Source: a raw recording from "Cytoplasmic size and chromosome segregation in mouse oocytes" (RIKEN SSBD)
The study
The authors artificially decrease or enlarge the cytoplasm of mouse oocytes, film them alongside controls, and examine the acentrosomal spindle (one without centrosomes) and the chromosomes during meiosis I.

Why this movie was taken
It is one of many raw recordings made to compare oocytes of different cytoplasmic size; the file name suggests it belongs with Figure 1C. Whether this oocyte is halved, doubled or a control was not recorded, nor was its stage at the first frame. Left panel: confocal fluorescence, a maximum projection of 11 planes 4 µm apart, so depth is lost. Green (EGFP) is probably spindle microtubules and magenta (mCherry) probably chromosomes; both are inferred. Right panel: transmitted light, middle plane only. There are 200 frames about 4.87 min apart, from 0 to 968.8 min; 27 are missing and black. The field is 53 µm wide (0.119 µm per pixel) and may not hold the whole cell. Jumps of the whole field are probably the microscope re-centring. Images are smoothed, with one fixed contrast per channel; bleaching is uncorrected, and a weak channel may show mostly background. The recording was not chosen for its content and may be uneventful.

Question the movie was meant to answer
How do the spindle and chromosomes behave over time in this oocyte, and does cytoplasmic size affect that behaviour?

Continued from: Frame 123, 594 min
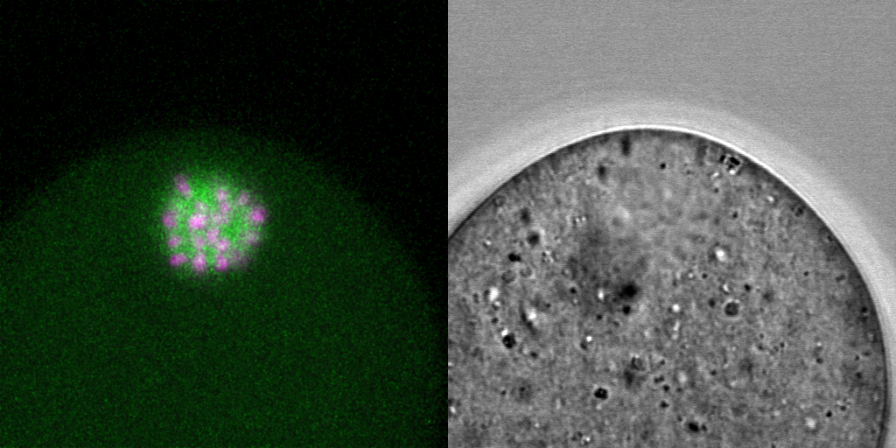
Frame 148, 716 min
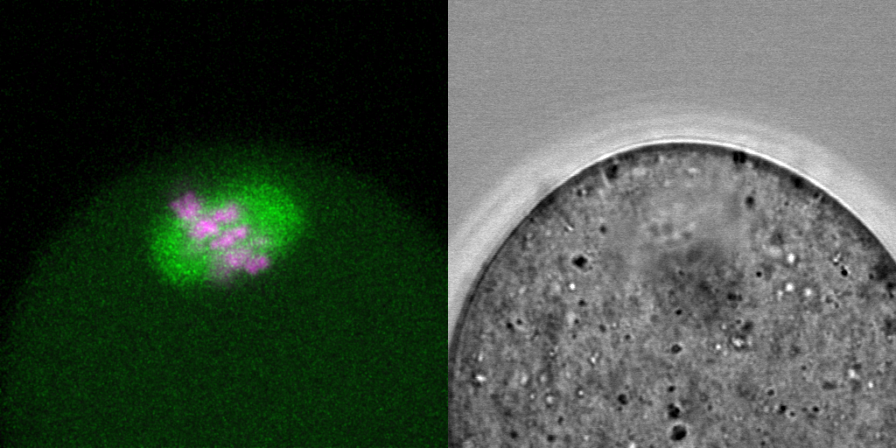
The oocyte holds its chromosomes on a bipolar meiosis II spindle, now seen from the side. The rosette persists at about 12–13 µm through 652 min; at 696 min EGFP signal extends beyond the chromosomes on two opposite sides, and by 716 min it forms a barrel about 19 by 11 µm, crossed by an 11–12 µm wide chromosome band. Because this width nearly matches the rosette, the earlier pattern was probably a metaphase plate viewed end-on, making the unpolarized ball less likely, though late bipolarization remains possible. Cell rolling could turn the view, as granules and cortical outline change too; spindle rotation is another explanation.

Several chromosomes lie as short rods along the axis, probably under kinetochore tension. Sister chromatids show no separation. Mouse eggs normally arrest here, with Emi2 restraining APC/C. The barrel lies broadly along the cortex, about 5 µm inside it, typical of metaphase II. It appears shorter than the 24 µm meiosis I spindle, but tilt may contribute.

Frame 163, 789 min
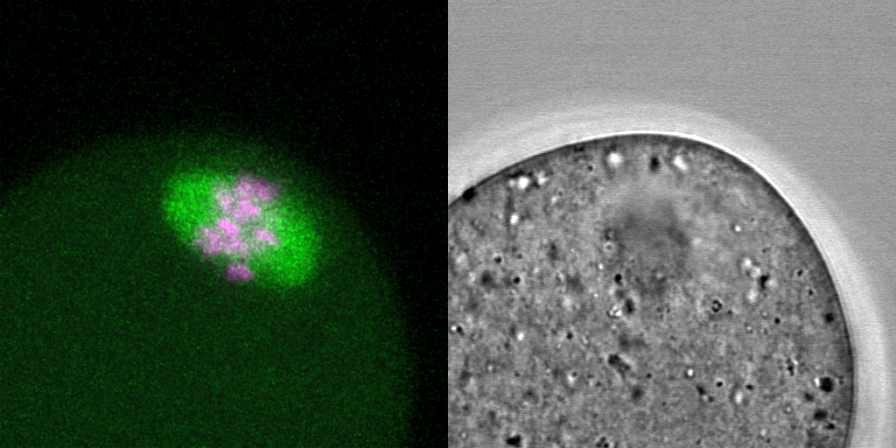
The oocyte is holding a stable bipolar spindle, consistent with metaphase II arrest. The EGFP barrel stays about 19–21 µm long and 11–12 µm wide as its view changes, suggesting balanced microtubule assembly, sliding and loss. This strengthens the earlier impression that it is shorter than the roughly 24 µm meiosis I spindle, although an axis tilted in depth could still hide some length.

The chromosomes look tightest at 740–764 min, with most within about 5–6 µm along the axis, then spread to about 7 µm by 789 min. Spindle length barely changes and no two sets move apart, so sister chromatids probably remain joined. An obliquely viewed plate could explain the spread, although small oscillations or partial misalignment are possible.

The spindle turns by about 45° in projection, unevenly and with brief reversals, but ends parallel to the nearby cortex and still about 5 µm inside it. Its position around the cell's centre turns about 30° in the same direction, and different granules come into focus. Most of the turn is therefore probably rolling of the whole cell, with the spindle held to its patch of cortex. Cortical anchoring, probably through actin, would fit, but actin is unlabelled.

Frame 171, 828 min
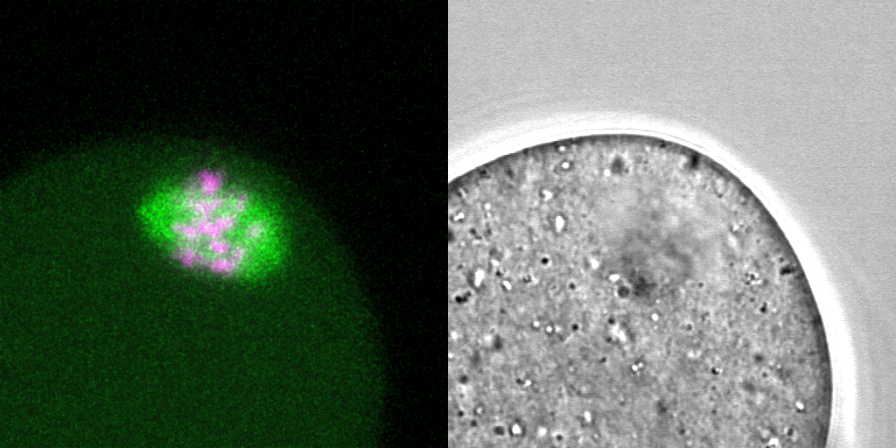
The oocyte continues to hold a bipolar meiosis II spindle without entering anaphase, as expected in metaphase II arrest. The EGFP barrel keeps both poles and its 10–11 µm width, remaining about 4–5 µm from the cortex in projection. Its apparent length falls slightly, from about 20–21 to 18–19 µm, while its axis turns by roughly 10°; greater tilt in depth could explain this without real shortening.

The chromosomes remain loosely arranged, with most spread over about 8 µm along the axis and one fainter body now toward a pole. Sister sets do not separate. The outermost chromosome appears on the inward side of the spindle at 789 min, but one projects on the cortical side by 823–828 min. Rolling, supported by changing granules, could reveal different parts of the same plate, though individual movements are possible.

This persistent spread makes a brief oscillation less likely than at 789 min, but an oblique plate still cannot be distinguished from incomplete alignment.

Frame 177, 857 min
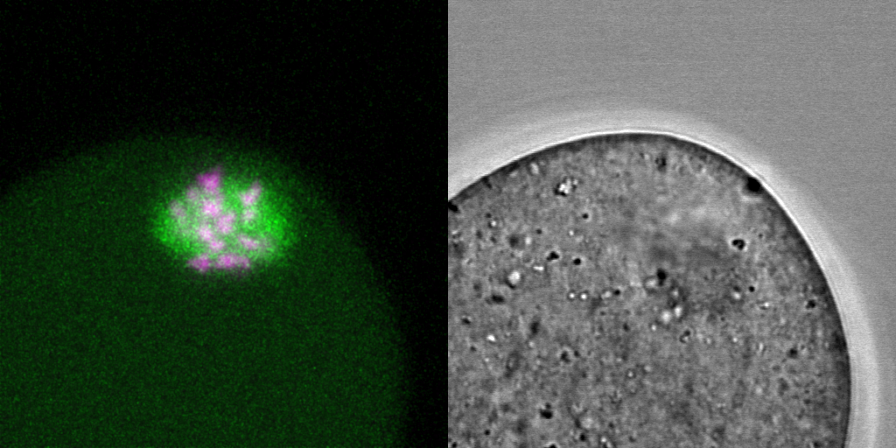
The oocyte continues to hold its meiosis II spindle without entering anaphase, and the view is probably becoming more oblique. The EGFP barrel shortens in projection from about 19 to 17 µm, while its width stays near 12 µm and its axis turns by nearly 20°. Its chromosomes keep most of their arrangement until 847 min; by 857 min they are spread over about 11–12 µm along the axis as well as 12 µm across it, with clearer gaps and several bodies around the rim.

This partly restores the earlier 12–13 µm rosette, as expected if the same plate is turning toward an end-on view, and so favours an oblique plate over worsening alignment. Changing granules fit cell rolling, but partial scattering in a shortening spindle cannot be excluded.

The chromosome at the cortical edge stays there throughout, about 4 µm from the cortex, and no two sets separate. Sister chromatids therefore probably remain joined, consistent with metaphase II arrest.

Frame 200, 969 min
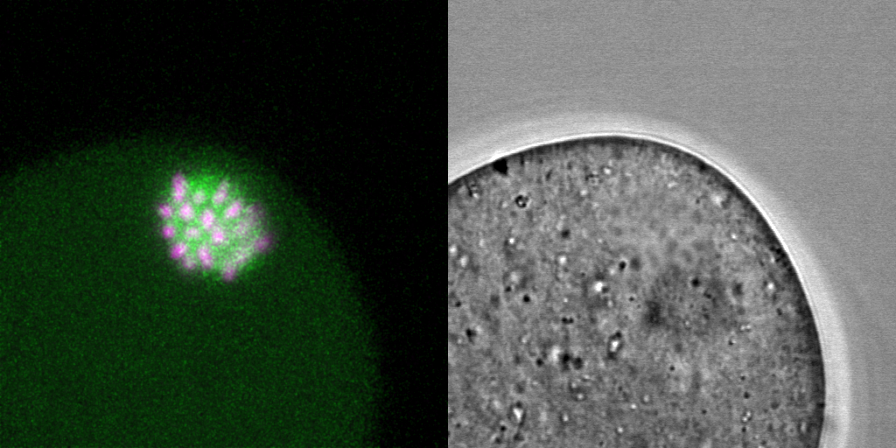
The oocyte is still holding its chromosomes on a meiosis II spindle, most likely at metaphase II arrest and now viewed nearly end-on. The barrel seen at 857 min becomes a rounded EGFP mass about 12–13 µm across by 876 min, with chromosomes spaced across it, and this rosette persists to the end. Many of the same short bodies appear together in the single transmitted-light plane, as expected of a flat plate lying close to that plane. This makes the scattering considered at 857 min unlikely. Changing granules again favour cell rolling.

About 20 bodies can be separated, close to the 20 dyads of a mouse egg, although overlap prevents a firm count. An end-on view could hide sisters parting in depth, but the bodies show no doubling and no second polar body is visible, so Emi2-type arrest probably continues.

The spindle stays about 5 µm from the cortex in projection. This oocyte completed meiosis I, but without its recorded condition it cannot show a size effect.

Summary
The oocyte assembles a spindle without centrosomes, from microtubules growing around its chromosomes, and divides asymmetrically to keep most of its cytoplasm. It began in prophase I with faint microtubule patches around its nucleus. Its nuclear barrier and nucleolus were both lost between 15 and 19 min. Microtubules surrounded the chromosomes by 44 min and formed a bipolar spindle by 92 min, which was longest near 107 min and then shortened and widened. The bivalents aligned slowly and reversibly: they gathered by 156 min, loosened again by 175 min, made their clearest plate at about 336–375 min and were still somewhat loose at 424 min. Homologues separated between 424 and 429 min, probably after the checkpoint released APC/C and separase, although neither was labelled. A polar body was protruding by 434 min, and the midzone bridge was gone from view by 511 min. Without rebuilding a nucleus, the oocyte gathered microtubules around the retained chromosomes by 511 min. Bipolarity was clear by 716 min. No second anaphase was seen through 969 min, consistent with metaphase II arrest.

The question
The movie answers this partly. It shows chromosome and spindle behaviour well: bipolar spindle by 92 min, imperfect and fluctuating alignment to 312 min, a better plate by 375 min, anaphase at 424–429 min, and a persistent meiosis II spindle to 969 min. No lagging chromosome was visible, but projection and five-minute sampling could miss one, and accurate segregation is unproven. Spindle tilt and cell rolling also limit judgement of alignment and of spindle position.

It does not answer the size question. The condition is unrecorded. Three other recordings from the set, also of unrecorded condition, show no simple link between size and timing: this oocyte (57–60 µm) took about 6.8 h from nucleolar loss to anaphase, the largest (about 65–70 µm) about 7 h, and two of about 55–61 µm about 9–10 h.

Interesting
1. The oocyte has a near-full-sized nucleus (23 µm) in a small cell. A sphere of 57–60 µm has roughly 50–60% of the volume of a 72 µm one, so cytoplasm was probably removed after growth; a naturally small oocyte is possible. Confidence is moderate. Whole-cell volume stacks and the manipulation log would test this.

2. The meiosis II spindle (about 19–21 µm) appears shorter than the late meiosis I spindle (about 24 µm, and 27–28 µm earlier). The difference is smaller in the two other oocytes where both could be measured (about 21 against 22–23 µm, and about 26 against 26–27 µm). The longest meiosis II spindle belongs to the largest of these cells. Cytoplasmic volume and nuclear-to-cytoplasmic ratio both affect spindle length in mouse two-cell embryos (PMC4757572), whereas mouse–pig nuclear transfer points to cytoplasmic components rather than volume in oocytes (PMC4728387). Confidence is low because of tilt and so few cells. Measure three-dimensional lengths in halved, control and doubled oocytes.

3. The polar body is large (about 28 by 20 µm). The spindle looked central in projection before anaphase, but out-of-equator focus and a protrusion arising within the cell's outline suggest it lay beneath the cortex in depth, so failed migration is not shown. In mouse oocytes, slow spindle movement after anaphase onset makes the furrow form deeper and the polar body larger (PMC7341875); a spindle that is long relative to a small cell might act similarly. Confidence is low. Label actin and membrane, image in depth, and relate pole depth and post-anaphase spindle speed to polar-body volume.

